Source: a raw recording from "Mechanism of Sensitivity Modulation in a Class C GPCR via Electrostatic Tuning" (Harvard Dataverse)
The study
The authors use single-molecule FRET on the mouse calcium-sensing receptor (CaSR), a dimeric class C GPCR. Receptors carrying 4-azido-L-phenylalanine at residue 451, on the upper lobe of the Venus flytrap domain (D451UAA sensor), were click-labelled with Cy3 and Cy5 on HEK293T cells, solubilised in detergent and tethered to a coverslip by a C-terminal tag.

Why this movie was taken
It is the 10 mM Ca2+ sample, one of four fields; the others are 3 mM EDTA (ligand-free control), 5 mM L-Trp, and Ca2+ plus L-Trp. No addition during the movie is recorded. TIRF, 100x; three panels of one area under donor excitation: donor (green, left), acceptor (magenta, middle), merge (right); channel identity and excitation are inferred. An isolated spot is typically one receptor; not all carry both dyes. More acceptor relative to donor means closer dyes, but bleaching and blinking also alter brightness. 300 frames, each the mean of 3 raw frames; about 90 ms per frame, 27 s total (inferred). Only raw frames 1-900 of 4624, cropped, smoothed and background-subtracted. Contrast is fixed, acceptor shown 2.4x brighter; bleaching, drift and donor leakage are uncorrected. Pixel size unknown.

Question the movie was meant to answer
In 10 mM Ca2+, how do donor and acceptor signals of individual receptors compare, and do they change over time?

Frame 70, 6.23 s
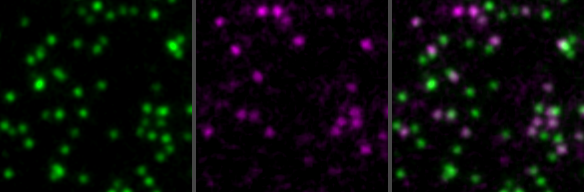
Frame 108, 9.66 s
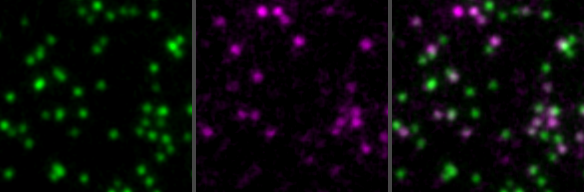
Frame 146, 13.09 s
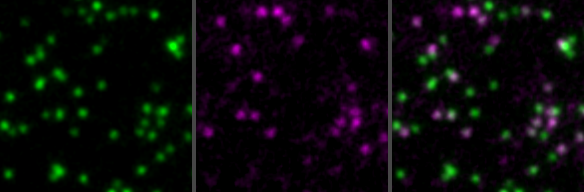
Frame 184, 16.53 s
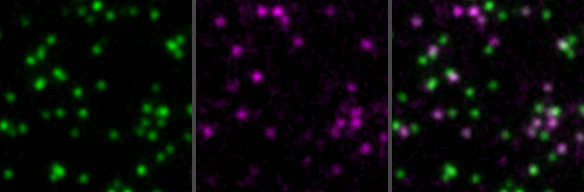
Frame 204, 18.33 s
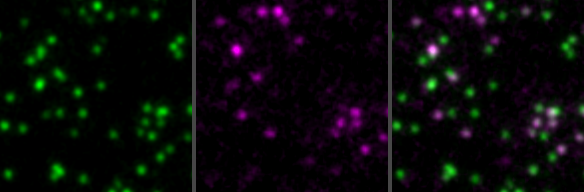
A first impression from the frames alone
Possible reversible excursions to a more acceptor-rich state in one cluster receptor. Seen in the merged close-ups: this spot is pale and mixed at 7.7-8.4 s, becomes more acceptor-rich from 9.2 s, peaks near 10.75 s, and relaxes by 11.6 s. It looks acceptor-rich again at 13.8 s and paler with weaker acceptor at 15.4 s. The notes do not describe this. Inference: repeated returns are what bleaching cannot give and what reversible lobe approach could give in Ca2+ without added amino acid. Cy3 blinking next door, Cy5 brightness changes and spillover are strong alternatives because the site is crowded. Opposing donor change is not established from the merge.

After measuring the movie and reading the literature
Acceptor glow wavers without a matching donor dip
One calcium-sensing receptor's acceptor dye brightened slightly for about two seconds without the donor dimming as it should if the receptor's halves had moved closer, and 8 of 36 other receptors across four conditions gave a similar signal, so this is more likely wavering dye brightness than receptor movement.

Two things count against the claim at the outset. Only one of the two proposed excursions stands above error, and it lacks the donor loss that lobe approach requires. The decisive test of acceptor-dye brightness, direct acceptor excitation, cannot be run on this excerpt.

The question is whether one receptor in a crowded patch, in 10 mM Ca2+, repeatedly brings the dyes on its two Venus flytrap upper lobes closer. Acceptor should rise, donor fall and total stay roughly constant.

I fitted the cluster jointly with fixed positions. Between about 9.0 and 11.1 s acceptor rises 16% (+12.7+-2.7) and falls back; donor changes by -0.9+-3.0 and total rises 11.8+-4.2. The rise survives aperture photometry and a changed emitter model, and the field is steady. The second episode, near 13.7 s, has the FRET-like sign, but each channel is below 2 SE. The reader's 'peak' at 10.75 s and 'pale' look at 15.35 s are single frames.

How much donor should have been lost? Over 21 acceptor-loss steps in these movies the acceptor-to-donor ratio spans 0.46-1.89, median 1.1. The median predicts a loss of about 11, well outside the measurement; the most lenient step predicts 6.7, within 2 SE. Transfer is disfavoured, not ruled out. A hidden Markov fit finds no transition in the window, whereas an injected 0.12 switch was recovered; a 0.04 switch was not tried.

Is the spot unusual? Of 37 well-separated two-dye receptors, 13 show a reversible acceptor rise above a shuffle null, and 9, including this one, do so with donor within 4%. They occur in all four conditions, including the calcium-free control. This one is the largest of the nine. The shuffle ignores frame-to-frame correlation, so the counts are somewhat generous.

Results that favour a real small movement: an opposing donor change in the last seconds, the sign of episode 2, and one EDTA receptor whose reversible rise does come with a donor loss. Results that favour crosstalk: a dimmer acceptor neighbour during episode 1 and an anticorrelated faint component.

The source paper, the nearest work opened, already reports reversible two-state switching with this sensor and places the calcium-favoured state at lower FRET, 0.29 against 0.41. A more acceptor-rich visit would therefore resemble the inactive state. Its selection rules would probably exclude this event.

Verdict: a small acceptor fluctuation is seen in one receptor; reversible lobe approach is not supported. Dye-brightness wander is my inference, at about 60%, and its cause is untested.

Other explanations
(1) Small real conformational or dye-orientation change, about 22%.
For: late decline and the sign of episode 2; lenient channel ratios leave episode 1 within 2 SE.
Against: donor flat and total up in episode 1; delta E about 0.04 against the paper's 0.12 state separation and 0.1 transition cut-off.

(2) Neighbour light or fitting crosstalk, about 12%.
For: crowded site. The bright donor at (163.5, 110.6) drops from about 170 to 89 at frame 103. The acceptor neighbour near (159, 110) is dimmer in episode 1 (difference -14). The faint adjoining acceptor component is anticorrelated with the target (-0.24), as exchange of light in the fit would give.
Against: the acceptor difference peaks on the target at (161, 123); dropping the component, or using an aperture, keeps the rise; correlation with the five other cluster receptors is -0.05 to 0.08. A dimming neighbour would lower an aperture reading, not raise it.

(3) Noise, about 4% for episode 1; episode 2 alone could well be noise.

(4) Lamp, focus or drift, below 2%. Bleaching cannot explain a reversible rise, though it could contribute to the late decline.

(5) Lobe approach as the Ca2+-activated movement, below 3%: at this residue the active state has LOWER FRET (0.29) than the inactive (0.41).

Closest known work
Nearest opened: PMC9033857 (the source). Same sensor and condition; reversible two-state switching of 0.12, anticorrelated traces selected, Ca2+ favouring the lower-FRET state. Here the change is about 0.04, upward, donor flat in the established episode. What is left as new: nothing biological; only that unselected spots in the deposited excerpts show donor-flat acceptor wander.

PMC11239528 (opened at selected passages): Cy3/Cy5 apparent FRET changes through dye photophysics without conformational change. That is illumination-dependent triplet behaviour in DNA duplexes, not a seconds-long fluctuation, so it supports the class of explanation only.

PMC9299836 and PMC10413646 (not opened): FRET sensors of domain motion in mGluR2, PMC10413646 at the single-molecule level.

PMC3893224 (not opened): cyanine-dye brightness depends on local DNA sequence; a lead only.

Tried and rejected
- Two-state HMM: no transition in the claimed window; injected 0.12 switch recovered. A 0.04 switch was not injected.
- Neighbour spillover as the whole cause, lamp or focus, saturation (one frame nearby): checks.
- My first count, rises of at least 10% in 20 of 37 spots, did not require reversal, a flat donor or a noise null. Replaced by 9 of 37.
- My first channel ratio, about 1 from two spots, was too narrow. Replaced by 0.46-1.89 over 21 acceptor-loss steps, which weakens the donor test.
- My first errors ignored autocorrelation; widened in a check, after which episode 2 is not established.
- Visible positive control: the neighbour at (140, 131) shows an opposing donor-acceptor change (HMM step at frame 72, delta BIC 188; 1-s r = -0.79), but acceptor changes 2.4 times more than donor, so it is not clean switching either.
- EDTA spot (37, 45) shows a reversible acceptor rise of 15% with donor -12% (p = 0.02): the comparison can find FRET-like events, and not all wander is donor-flat.

Raw-data handling: averaging three raw frames, sigma 0.7 px smoothing and enlargement could not make a rise of about 2 s on one spot, but averaging hides faster switching. A single background level per frame does not remove local glow; the fits had a constant for the fitted region only. The 2.4x acceptor display gain and smoothing exaggerate single-frame colour changes in the merge. Only raw frames 1-900 of 4624 are shown, which removes the direct-acceptor-excitation test and later behaviour.

